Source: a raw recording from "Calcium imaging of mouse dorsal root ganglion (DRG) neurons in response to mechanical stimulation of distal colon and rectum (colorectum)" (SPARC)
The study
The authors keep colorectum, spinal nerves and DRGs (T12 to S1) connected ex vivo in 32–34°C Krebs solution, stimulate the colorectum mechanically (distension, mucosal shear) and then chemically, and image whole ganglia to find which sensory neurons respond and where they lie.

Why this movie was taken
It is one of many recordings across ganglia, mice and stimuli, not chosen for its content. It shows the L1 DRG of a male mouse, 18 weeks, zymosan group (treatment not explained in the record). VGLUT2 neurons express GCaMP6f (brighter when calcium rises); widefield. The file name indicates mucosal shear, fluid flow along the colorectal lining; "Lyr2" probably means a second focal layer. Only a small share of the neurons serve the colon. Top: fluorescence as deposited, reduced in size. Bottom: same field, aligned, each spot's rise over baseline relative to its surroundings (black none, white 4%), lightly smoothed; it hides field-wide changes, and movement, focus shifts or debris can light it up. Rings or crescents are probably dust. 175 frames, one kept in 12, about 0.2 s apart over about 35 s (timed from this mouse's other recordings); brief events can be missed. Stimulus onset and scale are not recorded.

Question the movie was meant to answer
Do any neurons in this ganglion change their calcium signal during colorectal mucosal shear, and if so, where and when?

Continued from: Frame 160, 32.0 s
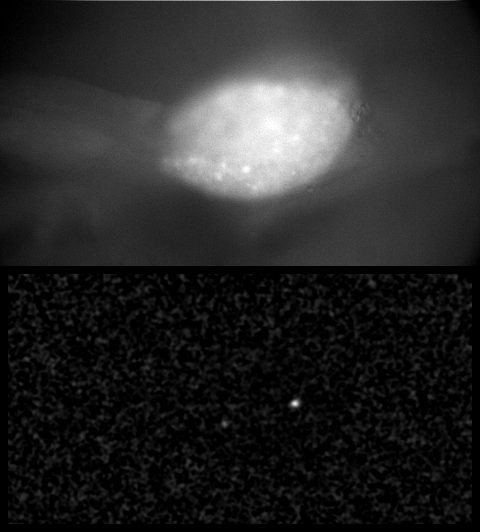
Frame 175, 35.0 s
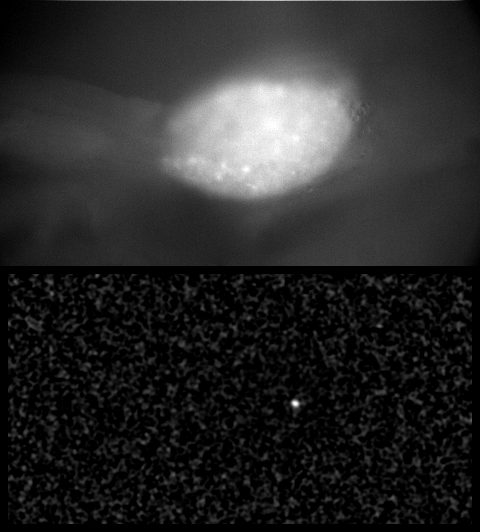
The deeper neuron, farther from the nerve trunk, keeps its calcium high from 32.0 s to the end, now four seconds after its strong rise became clear. In the fluorescence itself, which is not clipped, the soma gains about 6% by 32.2 s and about 7% around 34 s, and may slip a little in the last half second. Clearance took little more than a second in the other cells, so this one is probably still discharging, with calcium entry roughly matching removal. It is the longest strong response here, and its recovery is not recorded.

The neuron among the bright somata near the trunk stops or slows: its weak rise lasts to 32.8 s and then leaves only a faint flicker near 33.6 s. That divergence weakens a shared, steady drive, though shear could still excite cells that adapt differently. Another neuron, beyond the deeper one, probably fires briefly, as a compact rise appears at 33.2 s, peaks at 33.4 s and fades to a trace at 34.0 s.

So a few scattered neurons in this L1 ganglion do change their calcium, most strongly after 15 s. Without recorded stimulus timing, shear-driven and spontaneous firing cannot be firmly separated.

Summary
The L1 ganglion holds sensory cell bodies that report spikes from peripheral endings: spikes invading a soma open calcium channels, and GCaMP6f brightens until pumps and buffers clear the load. Most cells stayed quiet, including most of the brightly fluorescent somata on one flank. A neuron near the trunk fired at 4.2–4.8 and 5.2–6.6 s, and a deeper one gave small rises at 1.6–2.2 and 5.4–6.0 s. The ganglion shifted at about 6 s and returned by 13 s, with no clear firing from 6.8 to 14.9 s. A flank neuron farther from the trunk rose from 15.1 s, stayed high to about 16.7 s and recovered by about 19 s. The neuron near the trunk, probably the same as before, was active from 15.5 s, peaked near 18.3 s and recovered by 20.1 s. A new cell fired at 23.9–24.9 s, and a close neighbour of the near-trunk neuron discharged weakly at 26.6–32.8 s. Another deep neuron gave a small rise at 27–28.4 s, then a strong one from 30.6 s, still high at 35.0 s.

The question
This movie answers it partly. A few scattered neurons do change their calcium: three clear rises lie on the flank away from the trunk (15.1–18 s), among the bright somata (15.5–20 s) and deep in the cell mass (30.6–35.0 s). The last is also visible in the fluorescence itself at 35.0 s, unlike at 0.0 s. The smaller rises are probable where they repeat or last several frames (4.2–6.6, 5.4, 23.9, 27, 33.2 s). Whether shear caused any of them is not shown. The shift at 6 s may mark flow: it also starts near 5.6 s in this mouse's other shear recording, and in its two distension recordings it comes in four steps. If so, the near-trunk and first deep neuron fired beforehand, and the strong rises came 9 s or more later. The near-trunk site is active in all four recordings, including before the shift in the other shear one, which favours spontaneous firing. Field-wide changes and other depths remain untested.

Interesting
1. The strongest, longest responder, inconspicuous at rest, is the best shear candidate. A cell at the same site rose at about 18–29 s in the other shear recording and in neither distension recording, which would suit a mucosal afferent. But its delay after the shift was about 13 s there and 25 s here, it blipped before the shift there, and mucosal afferents are reported as rare in the mouse splanchnic supply and generally silent at rest (PMC6288476). Two recordings of each kind are too few. Timed, repeated flow with no-flow controls and colonic tracing would test it.

2. Timing can separate cells. In the other focal layer, a neuron beside this movie's flank responder fires with the four distension steps and starts with the shift under shear. No cell here is locked to the shift like that. The contrast is fairly certain; its link to pressure and flow is inferred from movement. Recording pressure and flow with the images would settle it.

3. Two cells near the trunk lie about half a soma width apart yet were active at different times. Shared targets or coupling through satellite glia, which strengthens after colonic inflammation in mice (PMC4602093), could link such neighbours, but two separate somata firing independently is simpler. Finer optical sectioning and gap-junction block would test it.

